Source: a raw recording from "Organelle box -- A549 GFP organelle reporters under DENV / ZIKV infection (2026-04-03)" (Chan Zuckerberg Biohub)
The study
Live A549 human lung adenocarcinoma cells, each well carrying one GFP-tagged organelle marker, were imaged in 3D every 6 h on an Andor Dragonfly spinning-disk confocal, in two uninfected replicate wells, one dengue-infected and one Zika-infected.

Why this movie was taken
It is one field of many in a systematic collection and was not chosen for what it shows. It comes from well C5 (dengue virus; 9 fields with this marker). Left: GFP-tagged GOLGA2, a Golgi marker, as the archive's maximum projection, which may not span the cells' whole depth; gamma 0.7, fixed contrast, reduced in size, brightest parts may saturate. Right: label-free phase reconstructed from brightfield, one plane. Scale 0.352 µm per pixel. There are 4 frames, at 0, 6, 12 and 18 h after the first; filming began a few hours after virus was added, dose not given. No channel shows which cells are infected, and the machine-predicted nucleus and membrane channels are not shown. Cells can move, divide or detach unseen between frames. Bleaching, drift and focus are uncorrected. Fields of one well may overlap and are not independent replicates.

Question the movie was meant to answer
Do the Golgi marker's distribution and brightness, and the cells' shape and number, change over 18 h in a dengue-exposed well, and how does this compare with uninfected and Zika wells?

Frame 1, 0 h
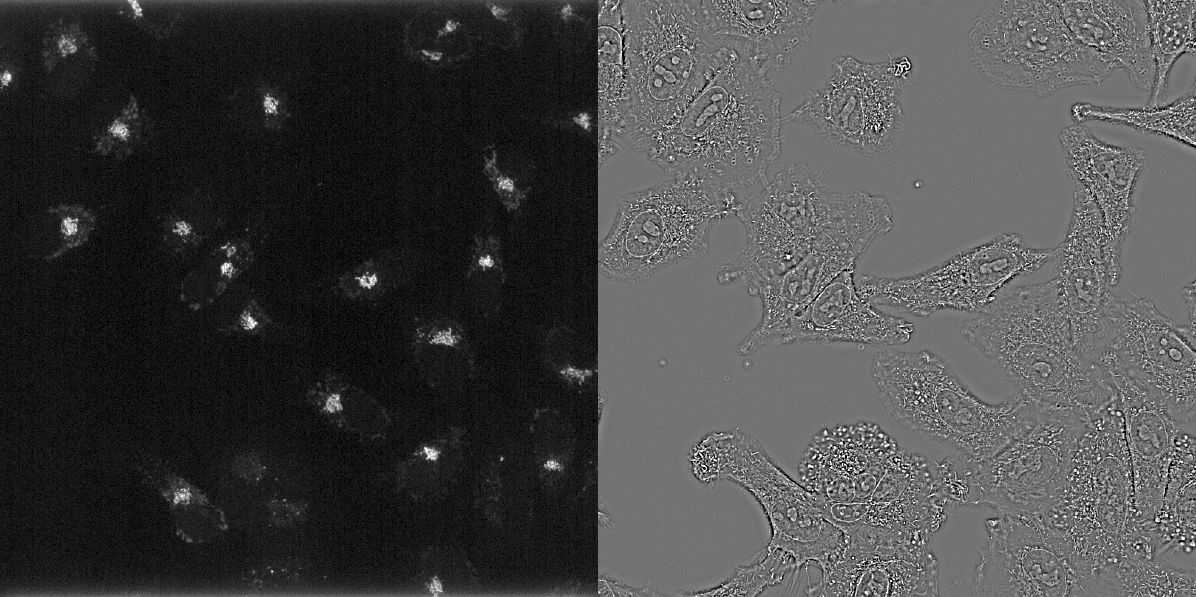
These A549 cells carry GFP on GOLGA2 (GM130), a matrix protein on the cis face of the Golgi, where cargo arrives from the endoplasmic reticulum (ER). In interphase, dynein gathers Golgi stacks along microtubules toward the centrosome, and matrix proteins including GM130 help link them into a ribbon beside the nucleus. From other work, dengue virus replicates on remodelled ER membranes, buds into the ER lumen and exits through the Golgi, where furin cleaves its prM protein. The experiment asks whether this traffic, or the stress it causes, reshapes the ribbon or costs the well cells.

A few hours after exposure, most cells keep an interphase Golgi: GOLGA2 forms one compact, knotted cluster per cell beside the nucleus. Weaker signal spreads around some clusters and nuclear rims; this could be marker outside the ribbon or autofluorescence. The cells are mostly flat and spread, with distinct nucleoli, in loose islands with open substrate between them. A few low in the field already differ: a granule-filled neighbouring group has only dim, dispersed GOLGA2 signal. Those cells may be stressed or express little marker, and probably differ too early for dengue to be the obvious cause. Infection cannot be assigned to any cell.

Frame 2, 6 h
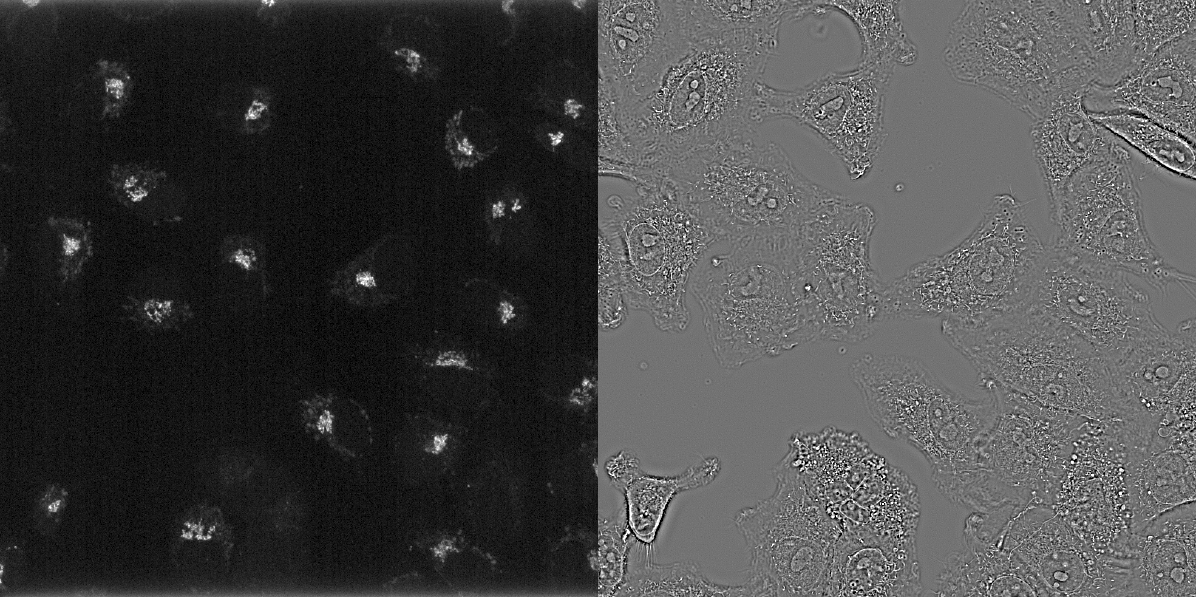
Over these six hours the cells mainly crawl and respread, while most keep a Golgi gathered beside the nucleus. GOLGA2 still forms one main cluster per cell, but several clusters in the upper-left island are looser, with visible gaps between bright elements. Across the flat cells the typical ribbon's radius, weighted by marker brightness, rises slightly, from about 2.1 to 2.4 µm. Ribbons are continually remodelled as cells move and nuclei turn, and uninfected fields shift by up to about 0.2 µm over the same interval, so this may be ordinary rearrangement; an early effect of the virus is neither shown nor excluded. In one cell on the right, two separate clusters lie side by side at the edge of what looks like a single nucleus, so its ribbon has probably divided.

The granule-filled cells low in the field stay attached, and their GOLGA2 remains dim and diffuse. One is now densely packed with granules or vacuoles, which may mean lasting stress, though low marker expression could explain the dim signal. Near the lower-left edge, a cell has a narrow body with two drawn-out arms, as in migration or retraction, yet its Golgi is compact. No widespread ribbon dispersal or clear cell loss is visible.

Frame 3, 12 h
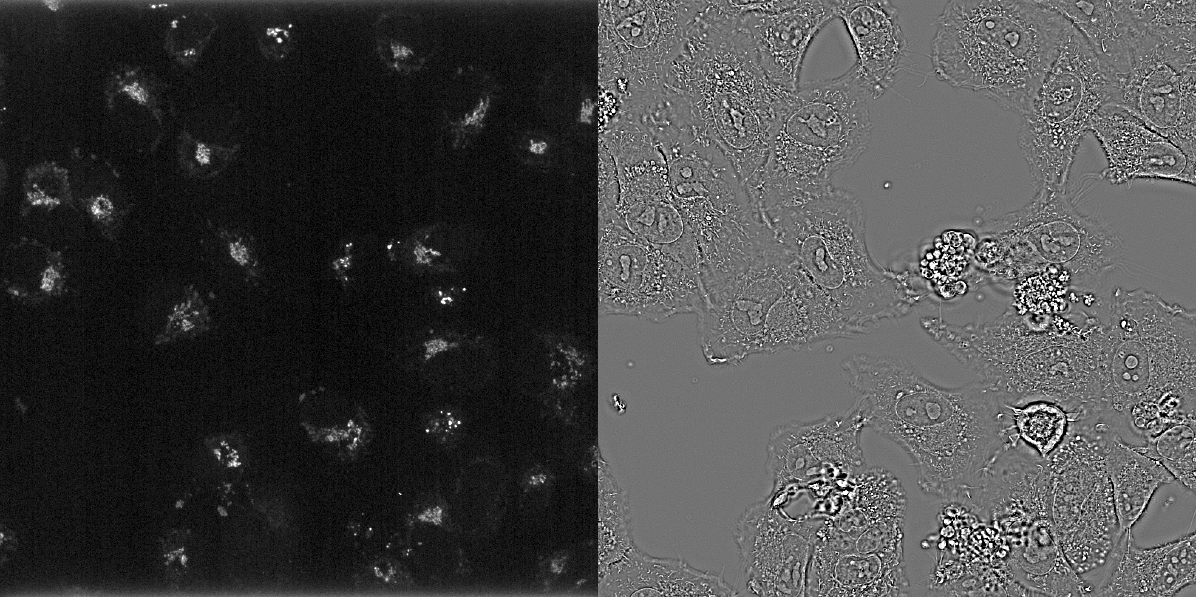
Several cells have begun to die over these six hours, and their Golgi has broken up. About seven shrunken, heavily blebbed bodies or collapsed masses now sit among flat neighbours, mainly in the centre, on the right and low in the field, an apoptosis-like form. Where several lie, GOLGA2 is reduced to separate bright puncta. One body occupies the former place of a spread cell with a compact Golgi, so it is probably that cell collapsed. In other apoptotic cells, caspases cleave several golgins (PMC4635215), which can help take the Golgi apart.

The Golgi is also opening in cells that still look healthy. It stays juxtanuclear in most, but the typical ribbon radius reaches about 2.9 µm, and one cell near the right edge has widely scattered elements. Uninfected fields at this time stay near 2.1 to 2.2 µm, with at most an occasional blebbed body. That makes handling or light alone less likely and favours infection, but one dengue well cannot separate virus from well.

Granular cells low in the field are still flat and dimly marked beside a collapsed mass, so granules alone have not meant prompt death; whether one of that group formed the mass is unclear. A rounded cell with retraction fibres has punctate GOLGA2 and could be dying or in mitosis, when the Golgi normally disperses. The two-armed cell is no longer recognisable; it may have respread at the field edge or left.

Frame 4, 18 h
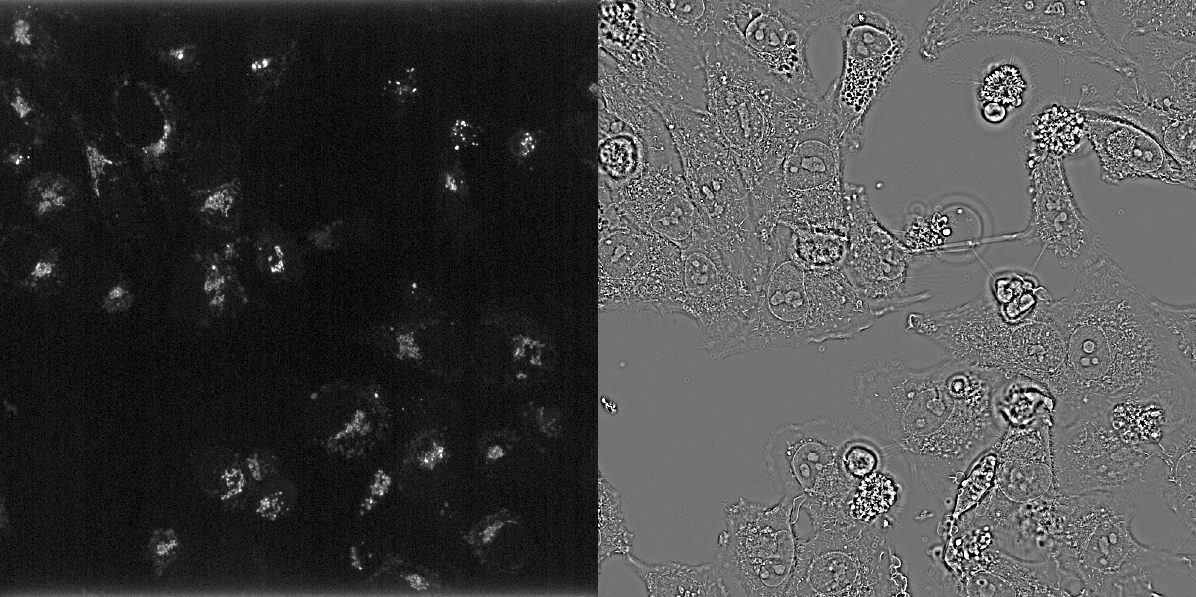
Death continues to spread, now into the upper-right group, and about a dozen collapsed or rounded bodies are present. A large flat cell and its neighbour there each had a gathered Golgi at 12 h; blebbed bodies now lie close to both sites, holding separate GOLGA2 puncta. These are probably the same cells collapsed, their Golgi broken up as they died, though the collapse fell between frames. The central bodies have thinned out or shifted, and the remains carry a faint haze or a few bright spots, consistent with Golgi breakdown and loss of marker. A distorted, refractile body with little marker lies close to where the rounded cell was, and no clear daughter pair is seen, so that cell more likely died than divided.

Two still-attached cells along the top have filled with sharp-edged vacuoles, while each keeps a small bright Golgi between nucleus and vacuoles. Most flat cells also keep juxtanuclear GOLGA2, yet their ribbons remain open, with a typical radius of about 3.2 µm against 2.0 µm in uninfected fields. The cell near the right edge, recognisable by its three nucleoli, has drawn its scattered elements partly together, so dispersal can be partly reversed. Golgi breakup is most complete in dying cells, but loosening extends to living ones. Other work found GM130 expanded or dispersed in dengue- and Zika-infected BHK-21 and Vero cells at 48 h (PMC8648732), so a response to infection is plausible here, though no infected cell is identified.

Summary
In A549 cells, GOLGA2 (GM130) marks the cis-Golgi. Microtubule motors and matrix proteins hold its stacks in a ribbon beside the nucleus, and dengue virions are known to leave cells through this organelle. At 0 h most cells were flat, with one compact GOLGA2 cluster each, though a granule-filled group already had dim, dispersed signal. By 6 h the cells had crawled and respread, and several ribbons looked slightly looser without obvious cell loss. By 12 h several cells had collapsed into shrunken, blebbed bodies, some holding only separate GOLGA2 puncta, and ribbons had opened in flat cells too. Granular cells were still flat beside one collapsed mass. By 18 h about a dozen collapsed or rounded bodies were present, some in the upper-right group, and two attached cells had filled with vacuoles. Surviving cells kept a juxtanuclear but more open Golgi. The form suggests apoptosis, in which caspases are known to cleave golgins, but nothing here confirms the death pathway or its cause.

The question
Partly answered. Within this field, blebbed bodies are absent or rare at 0 and 6 h and conspicuous at 12 and 18 h. In flat cells the typical ribbon radius grows from about 2.1 to 2.4, 2.9 and 3.2 µm (11 to 16 cells per frame). Marker brightness summed over each Golgi falls by about a fifth, while its peak falls by over a third. Three uninfected fields from two wells stay near 2 µm at 18 h and lose a fifth to a third of the summed signal, so the dimming here is mostly spreading plus a decline that controls share, perhaps bleaching. Those fields show at most one or two dying-looking cells each at 12 to 18 h and several likely divisions; their open substrate shrinks from about a third to a twentieth, whereas here it stalls near a fifth after 6 h. This fits a smaller net gain of cells, though division and migration were not followed. A second field of the dengue well also has blebbed bodies and looser ribbons at 12 h, with partial recompaction and stronger dimming at 18 h. One Zika field, denser at the start, has blebbed bodies by 6 h and ribbons near 2.8 µm at 18 h (only four measurable cells). Both exposed wells thus differ from controls in the same direction, but with one well per virus and no infection marker, this is an association, not proof that dengue causes the deaths or the loosening.

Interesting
1. Survivors may be engulfing dying neighbours. At 18 h several rounded, sharply bounded bodies lie within the outlines of spread cells. They could instead rest on top or be large vacuoles. Confidence is low; 3D imaging with membrane and LAMP1 labels, plus blocking of phosphatidylserine recognition, would test this.

2. Vacuolation may be a late response to infection that spares the Golgi at first. Two attached cells are packed with sharp-edged vacuoles at 18 h yet keep a small, bright Golgi; similar cells appear at 18 h in another field of the dengue well and were not seen in three uninfected fields. Granulation is a different matter, since granular cells were present from the start and some stayed flat to 12 h. Confidence is moderate to low; imaging every 10 minutes with lysosome, ER and caspase reporters, then staining for viral antigen, would test whether vacuolated cells are infected and whether they die.

3. Golgi fragments may outlast the initial collapse. Central remains had puncta at 12 h and mostly haze or a few spots at 18 h, perhaps as membranes ruptured later. Identity between frames is uncertain, so confidence is low; frequent imaging with a membrane-permeability dye and a second Golgi marker would test this.

